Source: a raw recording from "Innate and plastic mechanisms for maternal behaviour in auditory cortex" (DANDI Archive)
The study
Pups away from the nest emit ultrasonic distress calls, and virgin females can learn to retrieve them while co-housed with a mother and litter. The authors image calcium in excitatory or inhibitory auditory cortex neurons of female mice during pure tones, pup calls and calls morphed in tempo. They ask how much call sensitivity is innate and how pup experience and oxytocin shape it.

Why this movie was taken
It is one of many recordings in a series on co-housed virgins, tested for retrieval every 12 h and imaged at baseline, first retrieval and 24 h later. This one is mouse NV28 (C57BL/6), 24 h after first retrieval, in vivo. Pup calls with changed inter-syllable intervals were played; sound times are not stored. One grey panel shows two-photon imaging of a calcium indicator (type not recorded) in inhibitory neurons; a cell brightens as calcium rises with firing. The clip is a 59.14 s excerpt (232 frames, about 0.26 s apart) of a longer recording, with a 3-frame running mean (0.8 s), slight smoothing and fixed contrast. Motion and bleaching are uncorrected. Scale is not recorded; orientation may be rotated or mirrored. Nobody chose the clip for its content, so it may be uneventful.

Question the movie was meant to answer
Do inhibitory neurons change in brightness while morphed calls are played, and if so which cells, when and for how long?

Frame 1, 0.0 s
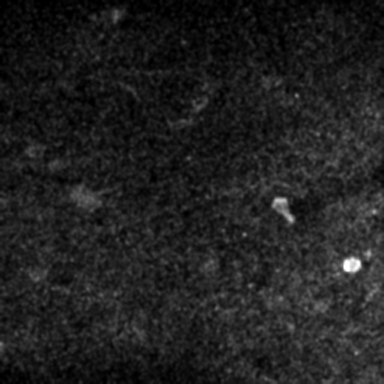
Inhibitory interneurons in this mouse's auditory cortex use GABA to limit how strongly and how long neighbouring neurons fire. In cortex generally, sound-driven input recruits them together with excitatory cells, and their inhibition helps sharpen timing. Spikes open voltage-gated calcium channels, and the indicator brightens within fractions of a second, then fades more slowly as calcium is cleared. The recording asks whether these cells follow pup calls whose syllable spacing has been altered, one day after this virgin first retrieved a pup.

At the start most of the labelled population is probably at low calcium, since only a few somata rise above a dim, grainy neuropil of fine processes. One compact, round cell is by far the brightest and has a slightly dimmer centre, as expected if the indicator is mostly kept out of the nucleus. A second cell, moderately bright, tapers into a short, thick process, probably a proximal dendrite. A broader, faint soma far from both, and a few fainter patches, may be quiet, weakly expressing or out of focus.

A single frame cannot separate firing from high expression. The round cell could be active, heavily loaded or unhealthy with chronically raised calcium; only its changes over time will tell.

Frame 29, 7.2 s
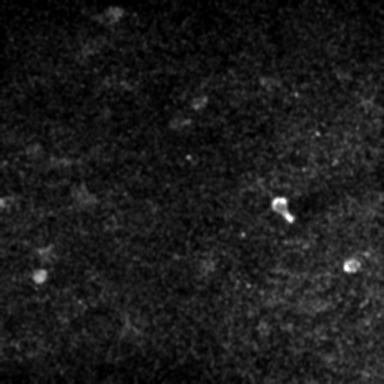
Calcium is probably falling in the round interneuron as the clip opens, because it brightens slightly to 0.3 s and then loses about a third of its signal by 1.8 s. Its rim and its paler nucleus dim together and fairly smoothly, as a sensor clearing after a burst would do, while the cell keeps its outline. The labelled neuropil is also raised at 0.5 s on both sides of the field and settles by 2 s, so some input may have been shared. The ring left behind makes the unhealthy, indicator-filled reading less likely.

The small far interneuron then rises, from a faint patch to a compact soma, peaking near 4.1 s, dimming around 6.5 s and climbing again by 7.2 s. Neuropil brightens mildly twice over the same stretch, near 4.4 and 5.7 s. Brief firing is the likelier cause of both.

The tapered cell is brighter by 0.5 s, dips near 3.6 s and is bright again by 7.2 s. Fixed bright points in the tissue dim near 3.3 s too, so that dip, and the round cell's slight filling at 3.6 s, are probably movement. Without sound times, none of this can be tied to calls.

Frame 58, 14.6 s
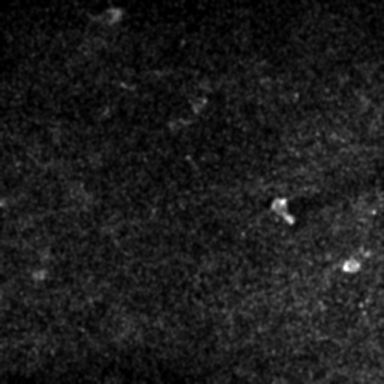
The tapered interneuron probably fires a short burst near 9 s. Its soma gains about 40% between 7.2 and 9.2 s, its process brightens with it and its pale nuclear centre fills, then all are back near their starting level by 10.2 s; a smaller rise follows at 11.3 s. Fixed bright points elsewhere hold their brightness through both, so a focal shift explains these less well than calcium entering and leaving soma and dendrite.

The small far interneuron peaks at about 8.7 s, almost together with it, and clears more slowly, dimming through 9.7 and 10.8 s to a faint soma by 12 s. The patch beside it and the neuropil on both sides rise modestly near 8.7 s, so the two cells may have shared an input. The smaller cell of the faint pair brightens alone near 11.8 s, which would suit independent firing.

The fall of the tapered cell at 14.3 s is different. Soma, process, fixed points and several faint somata all weaken together, so the tissue probably shifts slightly in depth. The round cell shows no clear transient, so most of its steady brightness is probably expression or resting calcium.

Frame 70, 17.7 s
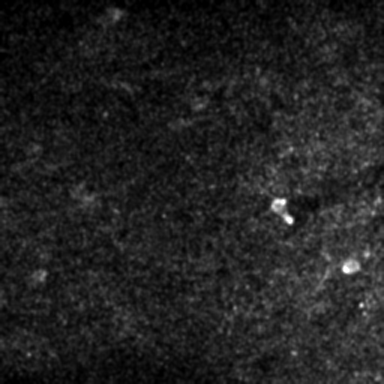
The inhibitory neuropil begins to brighten from about 17 s and is clearly raised by 17.7 s, mainly around the two bright cells, as if many fine dendrites and axons were receiving input at once. The tissue also shifts in depth from about 17 s, since fixed bright points dim and the field displaces slightly, so part of the changing picture is movement.

No soma gives a clear calcium transient before 17.4 s. The tapered cell recovers by about 15.4 s, sags again to 17.4 s, and is bright in soma and process at 17.7 s, which could be the first sign of a calcium rise or only a better-placed section. Its dip at 14.6 s therefore did not mark a lasting end of firing.

Thin neurites show near these cells: a beaded arc beside the tapered cell at 17.2 s, mostly gone by 17.7 s, and a straighter process near the round cell. Interneuron dendrites and axons are often beaded, but neither can be traced to a soma. Calcium could light them briefly, though the arc comes and goes as the plane moves.

The small far cell stays faint, with no renewed large transient.

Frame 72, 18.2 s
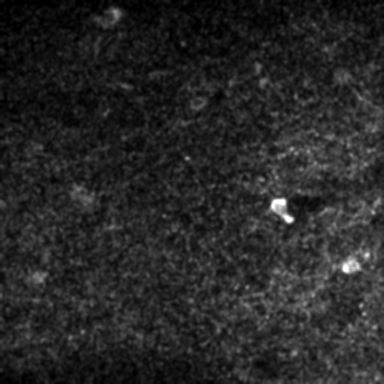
The inhibitory neuropil reaches its strongest level so far, rising by roughly a third to a half over most of the field and peaking near 18.2 s. Such a broad pulse suggests shared input to the dendrites and axons of many interneurons, inside and outside the plane. In another recording of this same field, made during tones, similar pulses recur about every 5 s while the somata keep their shapes, so a sound-driven response is plausible; without sound times it stays a guess.

The tapered interneuron is gaining calcium too: its soma brightens over both steps from 17.7 to 18.2 s and its paler centre partly fills. The round cell also stands above its level of a second earlier, although it looks patchier, so both bright somata rise with the neuropil.

The tissue is out of its usual depth here, since fixed bright points remain dim, and the straight neurite beside the round cell fades. Movement therefore contributes, but a section that has lost focus on small points should not gain light everywhere.

The dark gap beside the tapered cell, free of labelled neuropil, is probably a blood vessel.

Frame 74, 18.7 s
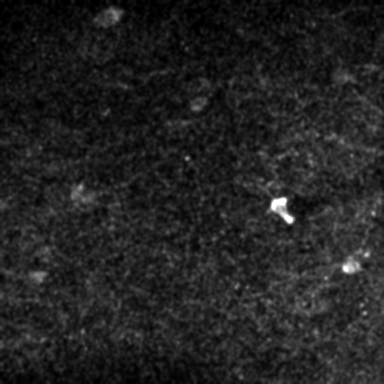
Calcium keeps rising in the tapered interneuron while the shared neuropil pulse begins to fade. The stretch linking soma and process fills in and brightens, and a fine neurite appears to leave the soma on the side opposite the thick process, as expected if calcium is spreading from soma into dendrites. The soma has gained well over half its signal since 17.4 s, and its brightest parts are at the display limit, so the true rise may be larger.

The neuropil, by contrast, is already dropping from its peak near 18.2 s on both sides of the field. Fine processes have a high ratio of membrane to volume and can clear calcium faster than a soma, so this order suits one burst of input followed by continued firing or slow clearance in the soma.

Some movement remains: fixed bright points are still dimmer than usual, the edge soma and a small ringed soma lose their dark centres, and the outline of the tapered cell may partly reflect a new section. The round cell falls back as the neuropil does. A faint ring near it is probably another soma.

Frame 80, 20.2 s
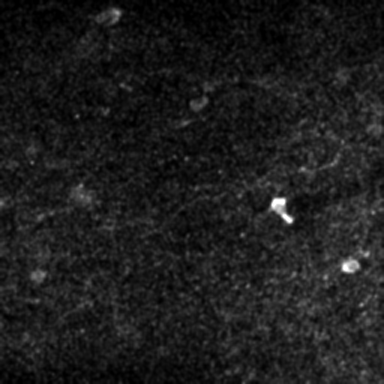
The tapered interneuron reaches the peak of a calcium rise near 19.2 s and then begins to clear it. Soma and process are brightest between 18.9 and 19.5 s, with the nuclear centre filled; by 20.0 to 20.2 s the soma is dimmer, the stretch between soma and process narrows and the fine neurite opposite fades. The shared neuropil pulse is already back near its resting level by 19 s, so this soma outlasts it by a second or more, as repeated spikes or slow clearance from a larger volume would produce.

The broad faint soma on the far side of the field also brightens, best near 19.2 s, and fades only partly; it may have been recruited with the tapered cell. The round cell stays near its resting brightness.

The tissue drifts in depth again from about 19.8 s, when fixed bright points start to dim, so the late narrowing of the tapered cell is partly movement. A beaded, curved neurite emerges beyond it from 19.7 s, too far from any soma to assign. The dark gap lengthens into a band, which strengthens the vessel reading. The small far cell remains faint.

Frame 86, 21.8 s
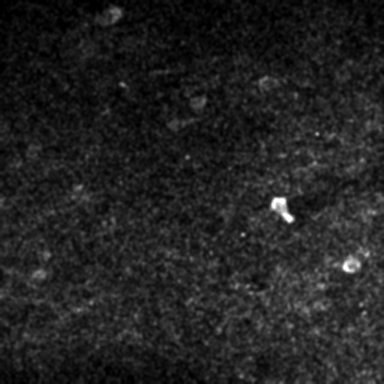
The inhibitory neuropil pulses again: after 21.0 s it brightens on both sides of the field, by about a quarter to two fifths over much of it, and is at a peak by 21.8 s. Shared input to many fine processes is the likeliest cause, because the gain reaches far beyond the round cell.

Before that, the tissue sits out of its usual depth. Fixed bright points, the tapered cell, the round cell and the small far cell all dim together to a low near 21.0 s, then recover together by 21.8 s; the round cell's ring blurs and sharpens over the same second. This is better read as a brief focal excursion than as a shared pause in firing. The tapered cell ends brighter, in soma and process tip, than it was just before the dip, so a small renewed calcium rise may ride on the recovery.

Its fine neurite is faintly visible again opposite the thick process near 20.7 to 21.0 s and is lost by 21.5 s, consistent with a real branch. The beaded neurite beyond it fades by 21.2 s. Small dark gaps, perhaps capillaries, stand out in the brightened neuropil.

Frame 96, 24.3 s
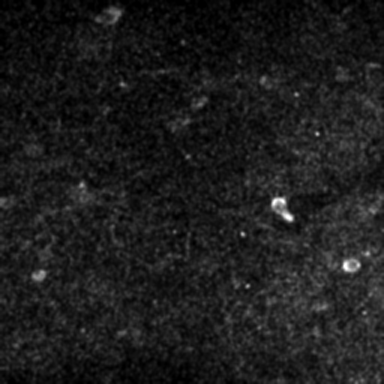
Two things look like activity here: a second neuropil pulse, then a calcium rise in the small far interneuron. The neuropil brightens again from 22.3 s, peaks at about 23.0 to 23.3 s across both sides of the field and is largely gone by 24.1 s. The round cell rises with it and falls back with it, so shared input to fine inhibitory processes, and to this soma, is plausible. Short neurites light in the same period and could simply be active ones. A small sideways jolt near 22.8 s adds some movement, but by 23.6 s fixed bright points have their usual strength while the neuropil is still raised.

The far soma is barely visible at 23.0 s and still faint at 23.8 s, then compact and clearly brighter by 24.3 s. A spike burst could do this within half a second, and the fainter patch beside it does not brighten. It follows the neuropil pulse by about a second, so it may reflect later or separate input; whether it decays smoothly will be the test.

The tapered cell dims steadily from about 22.0 s, and its soma opens into a ring around a dim nucleus as the extra calcium clears. A short neurite also appears at 24.3 s.

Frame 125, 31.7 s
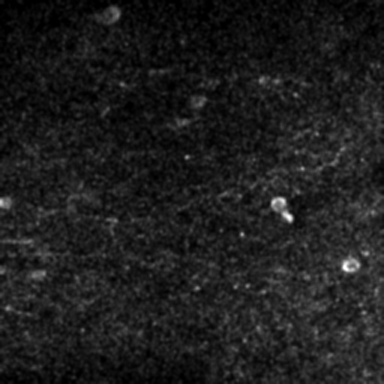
The small far interneuron completes a calcium transient. It peaks at 24.6 s, about two thirds above its level a few seconds earlier, and declines fairly smoothly through 25.6 s to a faint soma by 26.6 s. Fixed bright points hold their brightness over this time, so clearance after a short burst is the better explanation. A thin neurite nearby and the multipolar-looking soma show little more than a flicker. The far cell is then moderately raised again around 28 to 30 s.

The soma cut by the field border on the same side gives the next candidate. It is faint until 30.5 s, has about doubled by 31.2 s, and is only slightly lower at 31.7 s. A straight neurite appears nearby, but the tissue shows no general change of focus, so firing is likelier than a new depth.

Neuropil beyond the two bright cells pulses briefly near 26.9 s, chiefly on their side of the field, and more weakly on both sides near 29.8 s. The bright somata rise only slightly with these. A small displacement near 27.6 s accounts for a short dimming of the tapered cell. A beaded neurite beyond it lengthens from 29.2 to 31.7 s; calcium spreading along it or a small tilt could do this. The tapered soma is dim from about 30.2 s, while its process stays bright.

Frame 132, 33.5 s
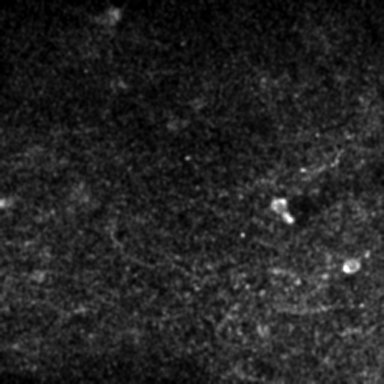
Individual inhibitory neurites and then the wider neuropil light up, most likely because calcium is entering fine dendrites or axons. A curved neurite in the neuropil between the far cell and the two bright cells emerges at 32.0 s, is clearest at 32.8 to 33.0 s and is fading by 33.5 s. A short process near the round cell strengthens over the same period, and a longer fibre beyond it shows from 33.3 s. The neuropil climbs from 32.3 s and is near a peak at 33.5 s on both sides of the field, strongest on the side of the field beyond the round cell.

Fixed bright points keep their average brightness and the field hardly shifts, so a change of depth explains this less well than shared input, although a small tilt cannot be excluded. The smaller cell of the faint pair brightens at about 32.5 s and then fades, which lowers its definition without needing a loss of focus.

The border soma stays raised to about 33 s, two seconds after its rise, and then starts to dim, as a cell that fired and is clearing calcium would. The tapered cell's soma is recovering by 33.5 s. The round cell's nucleus partly fills as the neuropil rises, so a modest calcium gain is possible.

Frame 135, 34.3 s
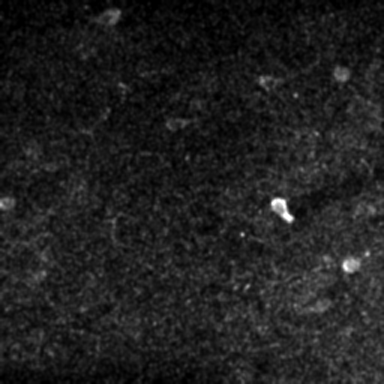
The neuropil pulse ends and the tissue probably shifts slightly at the same time. Signal in the fine inhibitory processes falls over about half a second from 33.8 s on both sides of the field, and the curved neurite, the beaded arc and the long fibre fade with it. A rise and fall this short is what brief shared input would give, so the disappearance of the threads does not argue against activity. The field is displaced a little by 34.0 s, so movement may help to erase the finest ones.

The tapered interneuron remains a candidate for a calcium rise. Its soma rim, neck and process brighten together over about half a second and merge into one continuous shape. A spike burst could load soma and proximal dendrite this way, but so could a section running along both; a slow, smooth decay would favour firing.

A round soma beyond the presumed vessel emerges from near background and is clearly visible by 34.3 s, and a smaller one with a tapering process becomes easier to see. The first gains enough light that firing is possible, although the displacement could have brought it closer to focus. The round cell falls back as its neuropil does. The small far cell stays faint.

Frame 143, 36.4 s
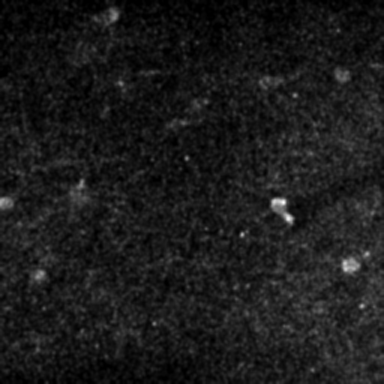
Three interneurons in different parts of the field probably fire in turn while the neuropil is quiet. The round soma beyond the presumed vessel keeps brightening from 34.3 s, peaks at about 35.6 s at more than twice its earlier level, and has lost much of that by 36.4 s. The small far cell rises more modestly from 35.1 s, is compact by 35.6 s and is still raised at 36.4 s, while the patch beside it remains faint. The border soma peaks near 36.1 s. Fixed bright points are at or above their usual strength for most of this stretch, so these rises are better explained by calcium than by cells drifting into focus.

Neuropil near the bright cells falls to a low level over the same time. The three somata therefore rise without a shared neuropil pulse, which suits separate or spontaneous firing better than one common input.

The tapered interneuron fails the test set at 34.3 s: it dims at once by 34.8 s, partly recovers by 35.8 s, then loses signal along its soma and neck at 36.4 s. This is not the smooth decay of one transient, so its earlier rise was probably mostly a change in section. A slight displacement returns near 36.4 s. The round cell becomes patchy without a net gain.

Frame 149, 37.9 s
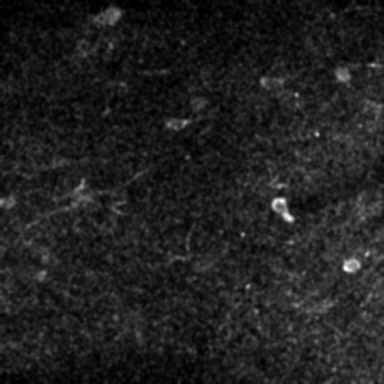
A group of interneurons is being recruited together by the end of this interval. From about 37.4 s the multipolar cell's broad soma brightens with several thin processes radiating from it, two of them long, while the soma with a tapering process, the round soma beyond the presumed vessel and the border soma gain signal within the same half second. The neuropil rises with them on both sides of the field. Fixed bright points are at normal strength by then, so shared input is a better explanation than arrival at a new depth. A branched neurite nearby lights too; it may be a distant dendrite of the multipolar cell or belong to another active cell.

Its radiating dendrites make the broad soma look like a multipolar interneuron, a common shape among cortical inhibitory cells, though shape alone does not give its subtype.

The earlier part differs. The small far interneuron and the border soma both fade by 36.9 s, when fixed points also dim slightly and the field is displaced, so movement probably adds to calcium clearance there. The tapered cell and the round cell show rings around dim nuclei from 37.4 s without a clear rise, so the recruitment spares these two somata.

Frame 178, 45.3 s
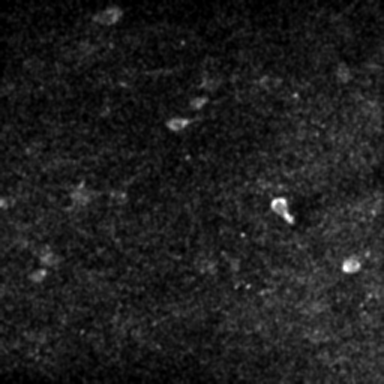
Interneurons are recruited in bouts here, the clearest group activity so far. The multipolar cell, the soma with a tapering process, the border soma and the round soma beyond the presumed vessel are all at least doubled in signal around 38.2 to 38.9 s, with a neuropil pulse at their start. The multipolar cell's long dendrites and the branched neurite are gone by about 39.2 s, while its soma fades only by 40.5 s. Calcium clears faster from thin dendrites than from a soma, and fixed bright points keep their strength throughout, so this order favours firing over a focal shift.

A second bout follows at about 43.3 s. The neuropil rises by roughly a quarter, the tapering, border and multipolar somata brighten again, the same branched neurite returns, and the small far cell and the patch beside it join; the patch is plainly a second soma by 44.0 s. The tapering soma also rises alone near 41.0 s and again at 45.1 s, so it is not simply following the group.

The two brightest cells take little part. The tapered cell stays bright, dimming briefly at 44.0 s, and rises modestly at 45.1 s. The round cell fills in from 44.5 s; a slow decay would favour firing.

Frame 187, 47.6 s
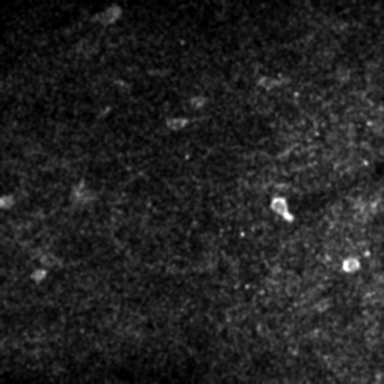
The inhibitory neuropil around the two bright cells is being driven again. It brightens and turns thread-like from about 46.9 s and is near its peak at 47.6 s, mostly on this side of the field, while the far side changes little. Calcium entering many dendrites and axons through shared local input would do this. Bright points and short neurite segments stand out with the glow, but the fixed points and the field position stay steady, so newly active processes explain them better than a new layer.

Somata take part unevenly. The round cell's signal climbs by about a third between 46.1 and 47.6 s, the border soma roughly doubles by 47.6 s and the small far cell is raised. The soma with a tapering process instead dims from its 45.1 s peak to 46.6 s and recovers only a little, and the patch beside the small far cell fades. Such a mixture fits selective recruitment, with some cells firing as others clear calcium.

The round cell first fails the test set at 45.3 s, losing its filled look by 46.1 s too quickly to show a slow decay; its later rise with the neuropil is better evidence of activity. The tapered cell is briefly brighter at 46.1 s but has no sustained transient.

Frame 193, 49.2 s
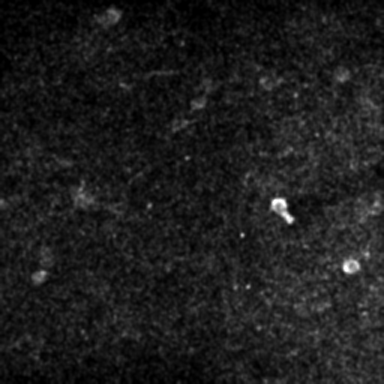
The neuropil pulse around the two bright cells peaks near 47.9 to 48.1 s and then clears over about a second, reaching nearly its resting level by 49.2 s. Calcium clearance after a brief shared input to fine dendrites and axons explains this gradual fall well. Threads and bright points go with the glow, as they should if they were active processes, and the fixed points keep their strength.

Both bright somata follow it modestly. The round cell holds about a third above its 46.1 s level until 48.6 s and then declines, and the tapered cell is raised by a similar amount over 48.1 to 48.6 s and is falling by 49.2 s. The round cell briefly shows a short stub, perhaps the base of a dendrite filled with calcium.

Other cells diverge. The round soma beyond the presumed vessel brightens from 47.9 s while the border soma drops quickly, the soma with a tapering process thins to a streak by 48.6 s, and the small far cell stays raised without a clear peak. A slight displacement near 49.2 s may blur the last of this, but the different timings suggest that neighbouring interneurons did not all receive the same drive.

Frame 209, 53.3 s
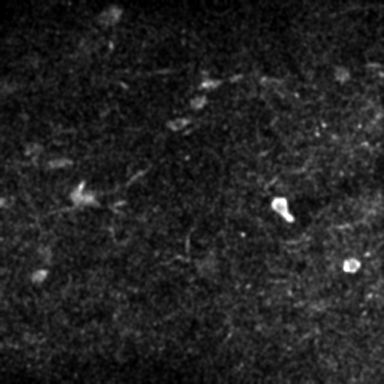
Interneurons across the field fire in a staggered sequence that builds to 53.3 s. The tapered cell leads, rising from 50.7 s to a sharp peak at 51.7 s in soma and process, falling by 52.2 s and rising again to 53.3 s, when soma and neck fill. The round cell follows, gaining more than half its signal between 50.7 and 52.7 s with its nucleus filling too, so both bright cells probably have real calcium rises.

The multipolar soma is faint until 51.7 s, strengthens from 52.0 s and more than doubles by 53.3 s, with bright dendrite stumps and thin processes, much as at 37.9 s. Branched neurites near it return, and a soma beside the smaller cell of the faint pair lights with its process. The small far cell starts late, faint until 52.7 s and compact by 53.3 s.

The neuropil climbs gradually on both sides over the same two seconds. Fixed bright points dim slightly near 52.2 s but are normal by 53.3 s, so movement contributes little to the final picture. Shared input that reaches cells with different delays is the likeliest account, though without sound times its source is unknown.

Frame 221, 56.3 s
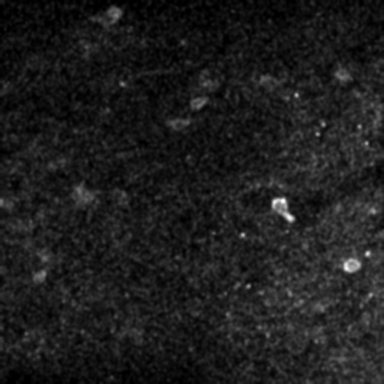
The group that fired around 53 s now clears its calcium, at different speeds. The multipolar cell loses its long, thin dendrites by 53.8 s, while its soma fades more slowly and is only about half as bright by 55.8 s. The small far interneuron peaks late, near 53.9 s at roughly double its resting level, and falls fairly smoothly to 55.8 s. The round cell drops from its raised level to its usual one by about 55 s, showing its ring again. Faster loss from thin dendrites than from somata is expected of calcium clearance, because fine processes have more membrane for their volume.

The tissue stays in focus during this fade: fixed bright points are, if anything, sharper near 54.3 to 55.3 s. Neurites across the field that vanish by about 54.8 s have therefore probably stopped being active rather than left the plane. The soma with a tapering process also dims, while the border soma peaks later, near 54.3 s, and the round soma beyond the presumed vessel stays raised.

The tapered cell's soma hollows and its neck narrows as its signal falls, unevenly, to a low level at 56.3 s. Neuropil weakens gradually on both sides.

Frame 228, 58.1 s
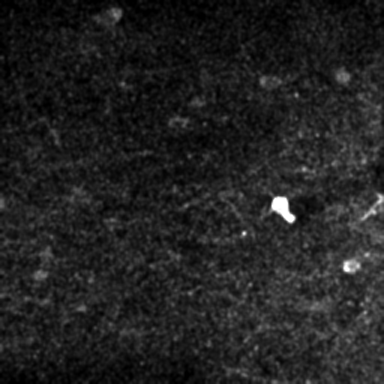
The tapered interneuron now gives the largest calcium rise so far, probably from a burst of spikes. Its soma rim begins to brighten at 56.8 s, the dim nuclear centre largely fills by 57.3 s, and soma, neck and process merge at the display limit from 57.6 s through 58.1 s. Fine neurites also appear beside the soma, as expected if calcium spreads through its dendrites. A focal shift alone could fill the nucleus, but the cell keeps its position and basic shape while far exceeding its level at 56.3 s. Saturation hides the peak, and no decay is visible yet.

The neuropil starts to rise as well, from about 57.3 s, and threads emerge across it. A branched process at the field border brightens over the same second, so it may be a co-active dendrite. Several small points dim near the end, so some movement may be starting.

Other somata respond little. The round soma beyond the presumed vessel has a short rise near 57.1 s, the round cell brightens only mildly and on one side, the small far cell stays faint and the multipolar cell keeps fading. The burst therefore belongs mainly to one soma, with wider input only beginning to show in fine processes.

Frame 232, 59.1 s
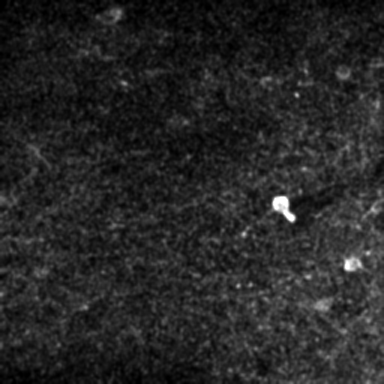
The inhibitory neuropil is still brightening when the clip ends: by 59.1 s it stands roughly a third to a half above its quiet level on both sides of the field, and threads of fine processes show throughout. Wide input to many interneurons could do this, and its peak is not seen.

The tapered interneuron's calcium meanwhile begins to fall as its burst ends. Its soma, neck and process stay at the display limit until about 58.9 s; by 59.1 s the lower soma and neck have dimmed and a paler centre reappears, while the upper soma and process tip remain bright. That makes at least 1.3 s of saturated signal since 57.6 s, from repeated spikes or simply slow indicator decay.

The tissue is also shifting, so both changes are partly uncertain. The field is displaced, the vessel gap lengthens into a band, the multipolar cell and the soma with a tapering process almost vanish, the small far cell fades, and a faint soma emerges near the round cell. The dimming of the tapered cell may then be partly a new section through its nucleus. The branched border process dims gradually from 58.6 s. The round cell brightens slightly.

One interneuron and the neuropil around it give plausible late responses, but without sound times neither can be linked to a call.

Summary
Inhibitory interneurons release GABA to limit and time the firing of their neighbours; spikes admit calcium, which the indicator reports. Over this minute the labelled neuropil brightened in repeated pulses of a second or two, often across most of the field: near 0.5, 4.4, 8.7, 18.2, 21.8, 23.1, 26.9 (one side), 29.8, 33.6, 38.1, 43.3, 47.9 (mainly one side) and 53.3 s, and still rising at 59.1 s. Somata rose more selectively. The tapered interneuron peaked near 9.2, 19.2, 51.7 and 53.3 s and was saturated from 57.6 to about 58.9 s. The small far cell peaked near 4.1, 8.7, 24.6 and 53.9 s, and the round cell was raised at 0.3, 18, 23, 48 and 53 s. The multipolar cell, the soma with a tapering process, the border soma and a round soma beyond the vessel rose together near 38.5 s, and the first three again near 43.3 s. Calcium left the multipolar cell's thin dendrites before its soma. The tissue shifted in focus mainly at 17 to 21.5 s and after 58 s, with smaller jolts elsewhere; for most of the clip fixed bright points kept their strength, so movement does not explain most of these changes.

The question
Partly. Inhibitory neurons do change in brightness: somatic rises last about one to three seconds, neuropil pulses one to two. The best responders are the tapered cell (18 to 20 s, and from 56.8 s to the last frame), the multipolar and tapering somata (38 to 40, 43, and for the multipolar cell 53 s), and the small far cell (8.7, 24.6, 53.9 s). Subsets are recruited together, but never every cell. None of this can be assigned to morphed calls, because sound times are missing. From 18 s the larger pulses tend to fall about 5 s apart, the spacing seen far more clearly in a tone recording of this same field, so sound-driven input is plausible; in this clip the rhythm does not clearly exceed chance. Stimulus times, motion correction and unsaturated intensities would be needed.

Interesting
1. The tapered interneuron's thick process borders a dark gap, probably a vessel. It could contact the vessel wall; interneurons that make nitric oxide help set arterial diameter in somatosensory cortex (PMC7556878). Confidence is low, since the contact may be a projection through depth and the subtype is unknown. A vascular dye, a z-stack and subtype staining would test it.

2. Neuropil pulses were often wider than the somatic responses, so much of the signal may come from axons and dendrites of cells outside the plane. Confidence is moderate, because the pulses did not track the brightness of fixed points and matched those in the tone recording. Recording the sounds, with silent trials, would show whether the 5 s spacing is the stimulus.

3. The multipolar and tapering somata lit with the neuropil at 38 and 43 s while the two brightest cells changed little. They may share an input, perhaps as one subtype. Movement or arousal is an alternative, since running raises spontaneous firing but lowers evoked firing in auditory cortex (PMC8058405). Confidence is low; running and pupil records with subtype labels would test it.

